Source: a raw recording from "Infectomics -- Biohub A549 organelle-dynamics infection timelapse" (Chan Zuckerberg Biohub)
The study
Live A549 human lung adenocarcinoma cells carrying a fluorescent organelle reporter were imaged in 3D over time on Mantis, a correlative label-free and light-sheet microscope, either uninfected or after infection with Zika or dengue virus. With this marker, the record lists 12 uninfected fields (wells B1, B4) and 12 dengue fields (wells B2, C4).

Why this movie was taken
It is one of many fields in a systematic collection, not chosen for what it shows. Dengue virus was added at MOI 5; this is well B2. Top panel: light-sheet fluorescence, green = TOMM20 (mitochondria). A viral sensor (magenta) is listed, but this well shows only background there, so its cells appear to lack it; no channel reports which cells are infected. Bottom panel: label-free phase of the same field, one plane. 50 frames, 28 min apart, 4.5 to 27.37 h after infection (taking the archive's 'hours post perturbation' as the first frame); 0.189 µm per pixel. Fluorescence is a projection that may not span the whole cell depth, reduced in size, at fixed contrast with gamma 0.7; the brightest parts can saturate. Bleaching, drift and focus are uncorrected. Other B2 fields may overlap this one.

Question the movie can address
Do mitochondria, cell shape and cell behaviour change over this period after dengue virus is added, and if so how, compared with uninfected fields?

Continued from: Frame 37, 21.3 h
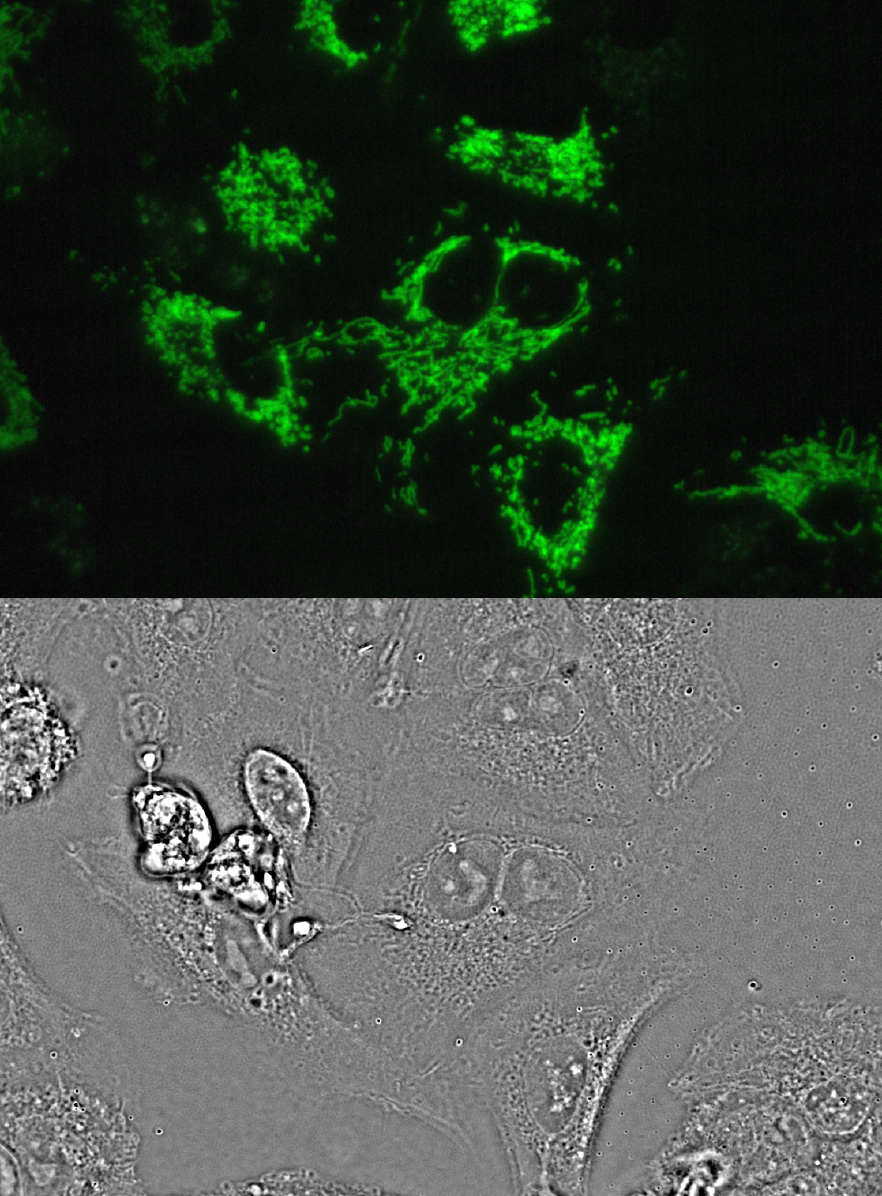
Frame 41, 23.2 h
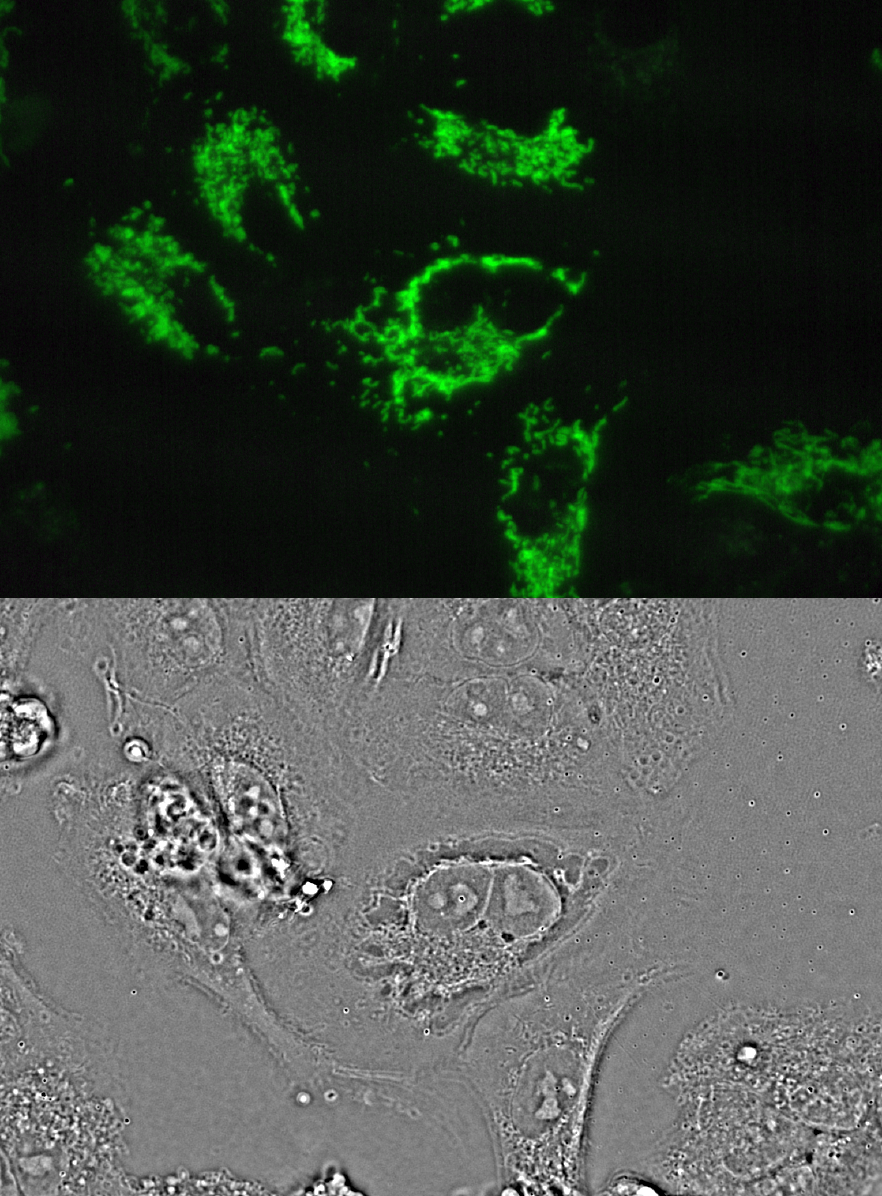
The probable binucleate cell contracts as one unit. It is still spread at 22.2 h; by 22.7 h its edge has pulled in, and by 23.2 h it is ruffled and gathered around both nuclei. Tubules reaching toward the newest daughter and trailing edge shorten, break into pieces and largely disappear, leaving thick perinuclear mitochondrial bundles and a compact mass below. A shared contracting margin supports one cytoplasm. Actomyosin contraction probably drives this; nuclei and nucleoli remain, so slow mitotic entry, stress and early death are all possible. The trailing cluster that was in short pieces at 21.3 h had long tubules again at 21.8 h, so that break-up was transient.

The cell above the debris neither divides nor dies: its disc of mitochondria opens into a ring, then a horseshoe, as it re-spreads with nucleoli intact.

The dead cells' masses become less refractile and more vacuolated where they overlie neighbours, which could be engulfment or simple breakdown. The left-edge ball shows its TOMM20 mass once more at 22.2 h, then only structureless haze from 22.7 h while its surface stays lumpy; it is partly outside the field, but lost mitochondrial structure without re-spreading strengthens the case for death. The mass at the lower margin extends a long stalk at 21.8 h, as dying cells can. Long tubules persist in the right-hand cell.

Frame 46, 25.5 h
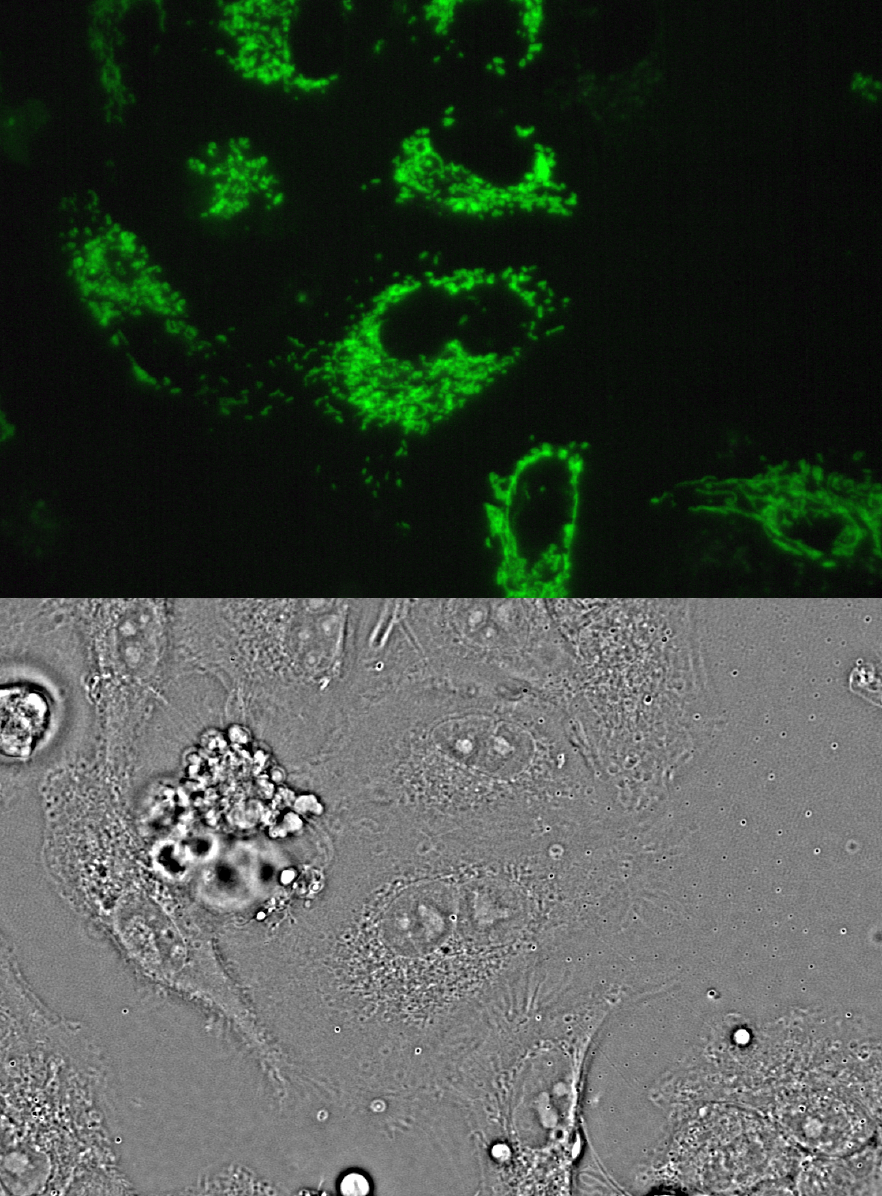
The reporter-bright cell above the debris very probably dies, the first such loss among the well-labelled cells followed in this island. At 25.0 h its mitochondria still form a crescent around the nucleus; by 25.5 h its lamella and visible nucleus are gone, its mitochondria are a small clump of short pieces, and a grape-like mass of blebs stands there. This favours apoptosis over mitosis, though old debris overlies it and could hide a rounded cell. Its re-spreading after 21.3 h was therefore only a reprieve, if that episode was related. Contact with dying cells, shared stress or dengue could contribute. The left-edge ball becomes a cluster of round blebs at 24.1 h and keeps only faint TOMM20 haze, while tubules beside it at 25.0 h belong to a flat neighbour; its death is now very probable.

The probable binucleate cell recovers, so its contraction was neither mitotic entry nor committed death. It flattens by 24.1 h with both nuclei intact. Mitochondrial strands enter the internuclear gap from both sides, nearly meeting at 25.0 h, then mostly withdraw. Its thick perinuclear bundles separate into short rods by 25.5 h, perhaps through fission or simply flattening. The right-hand cell keeps long tubules, so shortening is not general.

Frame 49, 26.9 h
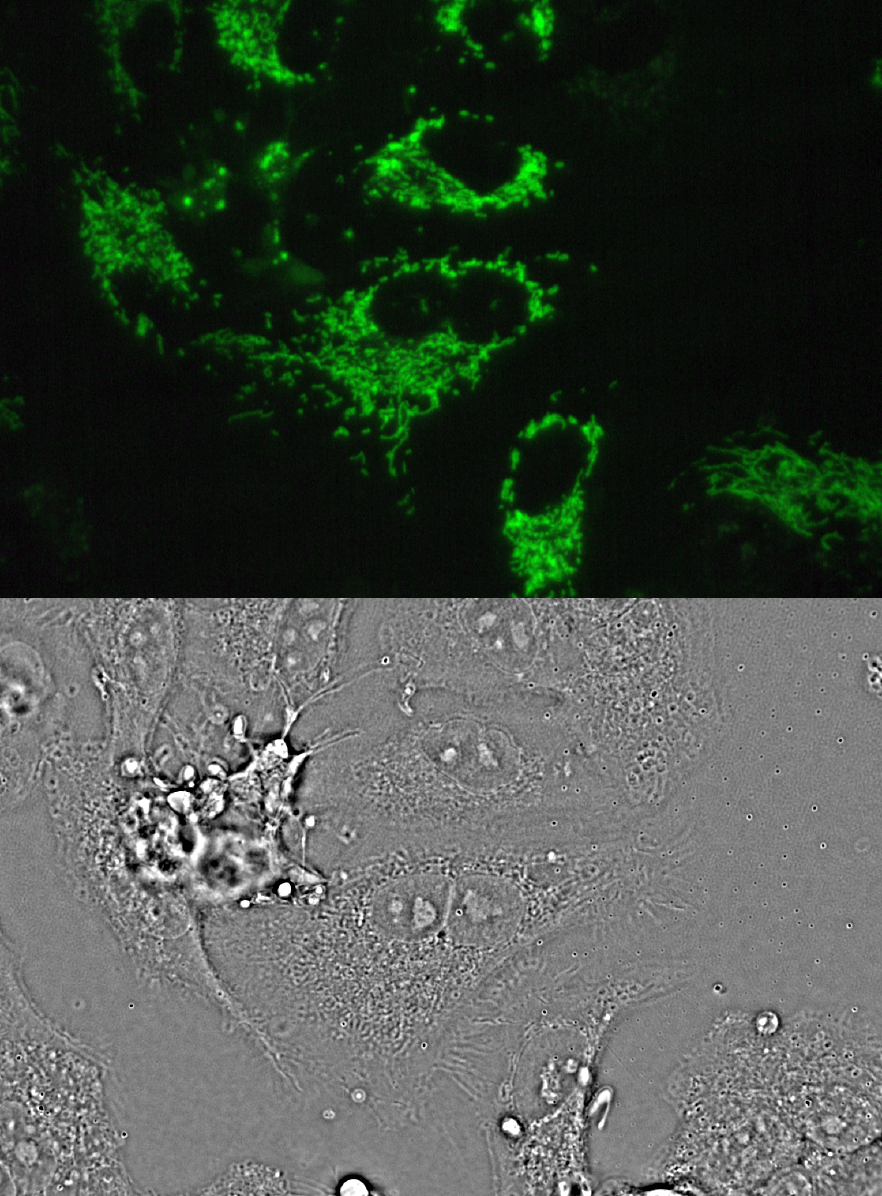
The reporter-bright cell above the debris breaks apart, making apoptosis much the best reading. At 26.0 h its mitochondria are separate round puncta in a faint haze within one blebbing ball. By 26.4 h the ball is splitting, and by 26.9 h its remains are refractile bodies strung on thin stalks, with small TOMM20 clumps scattered among them. The haze could be released reporter, out-of-focus material or autofluorescence.

The probable binucleate cell re-expands its network. Short perinuclear rods give way to longer tubules toward the newest daughter by 26.4 h and into the trailing lamella by 26.9 h, probably through fusion and microtubule transport, so its fragmentation was reversible. Its internuclear gap is again nearly clear.

The left-edge ball keeps its lumpy outline and faint structureless haze through 26.4 h, then is only a blurred remnant at 26.9 h; it is probably lifting off or leaving the field, as dead cells do. The tubules at that edge belong to a flat neighbour. In the lower cell, the perinuclear ring breaks into short pieces as mitochondria gather below, with irregular nucleoli, perhaps early stress. The right-hand cell keeps long tubules, so no uniform dengue-associated change is evident.

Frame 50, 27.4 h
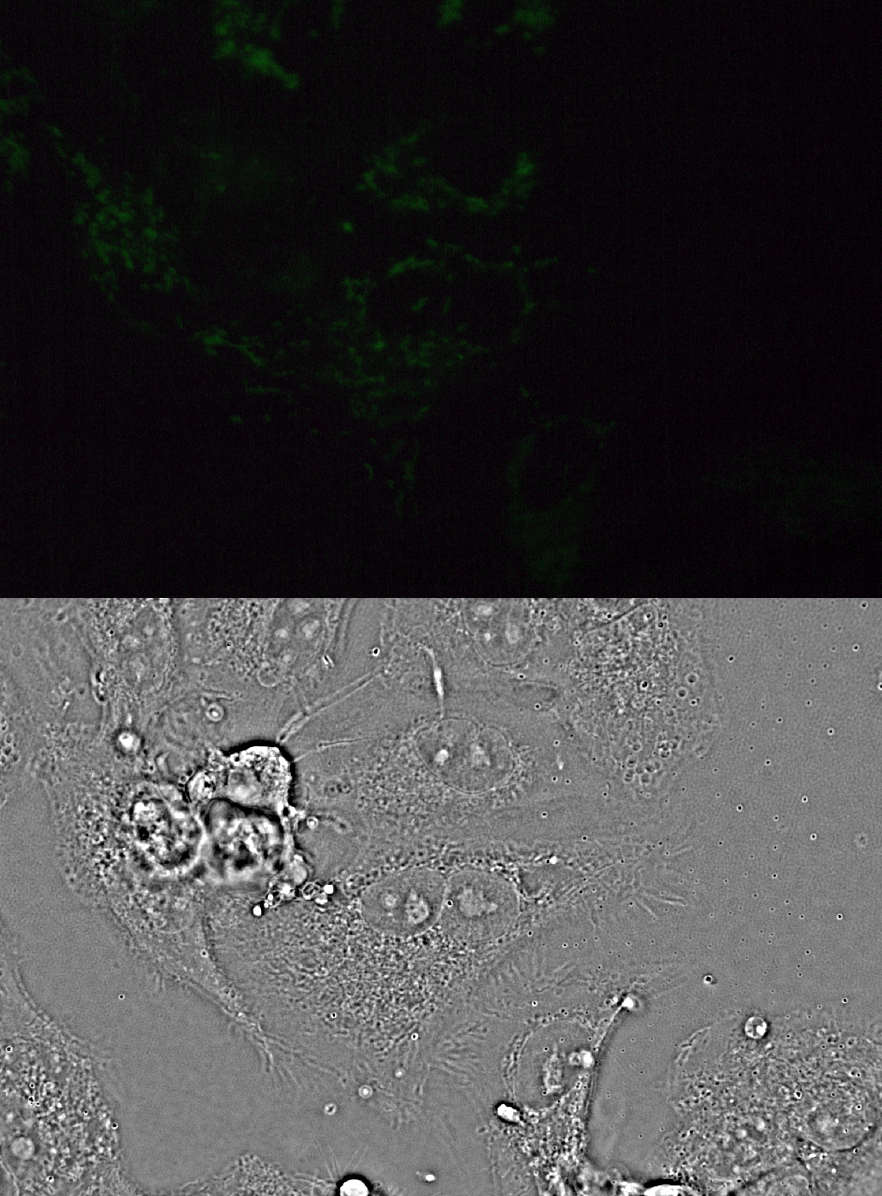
The surviving cells remain flat and attached at 27.4 h, with nuclei and nucleoli still visible, including both nuclei of the probable binucleate cell. TOMM20 signal falls sharply in every cell within one 28-min interval, most severely in the lower and right-hand cells, where little more than faint haze remains. Simultaneous reporter or mitochondrial loss without any change in cell shape is implausible, and uninfected fields filmed alongside also dim or blur at this same time point, so this is an illumination or focus failure; tubule length and brightness cannot be scored here.

The newly dead cell's remains draw together: the bodies strung on stalks at 26.9 h give way to a compact, smooth-edged mass beside the older debris. Residual contractility or collapse of the stalks could explain this. No ball remains at the left edge, consistent with a dead cell having detached or drifted away.

Across the movie, division and reversible mitochondrial remodelling coexist with three probable deaths in the island and probably two more at the field margins, but no uniform mitochondrial change emerges. Dying cells also occur in an uninfected field, so attributing these deaths to dengue needs an infection readout and counts over many fields.

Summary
These A549 cells move, divide and continually reposition their mitochondria, which TOMM20 outlines. The granule-rich cell divided at 5.4-5.9 h, two bright neighbours at 8.7-9.2 h, the lowest cell at 9.6-10.1 h and the upper-right cell at 13.4-13.8 h. In the bright cells, mitochondria became short pieces at rounding, were shared between daughters and re-formed tubules around the nuclei within about an hour, probably through fission, fusion and microtubule transport. From about 11.5 h, the central cell's two daughters came back together into a probable binucleate cell. Two later divisions, near 18 and 21 h, are probable. Both dim, granule-rich sisters collapsed, at 16.6 and 19.0 h, and a bright cell blebbed at 25.5 h; apoptosis is likely in all three. Two cells cut off by the field margins, at the left and lower edges, probably also died, from about 19-20 h. The probable binucleate cell contracted at 22.7-23.2 h, losing its peripheral tubules, then re-spread and rebuilt them by 26.9 h. The sudden signal loss at 27.4 h is optical; uninfected fields dim or blur then too.

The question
The movie answers this only partly. Mitochondria, shape and behaviour all change, but most changes follow division (8.7-10.6, 13.4-14.8 h), migration (7.3, 15.7 h) or death (16.6-19.9, 25.5-26.9 h). Tubules persist in surviving cells through 26.9 h: the mean unbranched stretch, crudely traced in projection, stayed between 1.44 and 1.54 µm across the movie, against 1.29-1.49 µm in three uninfected fields, while the same measure fell from 1.76 to 1.39 µm in the central cell at mitosis. A subtle or single-cell effect could still be missed. Fully followed divisions all precede 14 h and the probable deaths follow 16 h. Uninfected fields show divisions as late as about 26 h, but also death: in one, two neighbouring dim, granule-rich cells became blebbing balls at 21.3-21.8 h. Late death is therefore not specific to dengue, and light exposure, crowding or chance in so few cells remain open. With no infection readout and few fields compared, no change can be assigned to dengue.

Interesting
1. The dim, granule-rich sisters died about 2.5 h apart, some 11-13 h after their mother divided. They may have inherited damage or infection, or the first death may have stressed the second. Since two similar neighbours died almost together without virus, the dim, granule-rich state may itself mark fragile cells. The deaths are likely, the link tentative. Lineage tracking with a caspase reporter and viral-antigen staining, in infected and uninfected wells, would test it.

2. Two sister nuclei, about 28 µm apart at 10.6 h, closed to about 12 µm by 12.0 h and shared one mitochondrial band from 12.4 h; the cell later contracted as a unit. Late cytokinetic failure, with the bridge reopening, would explain this best, though fusion of separated sisters would look the same. I am confident they are sisters and fairly confident of one cytoplasm. A membrane label, a midbody marker and photoactivation across the supposed boundary would settle it.

3. That cell lost its peripheral tubules during contraction and recovered them within about 4 h, suggesting reversible stress or adhesion-linked transport. The change is clear, its mechanism unknown. Faster volumetric imaging with microtubule and membrane-potential markers, plus Drp1 or myosin inhibition, would help.

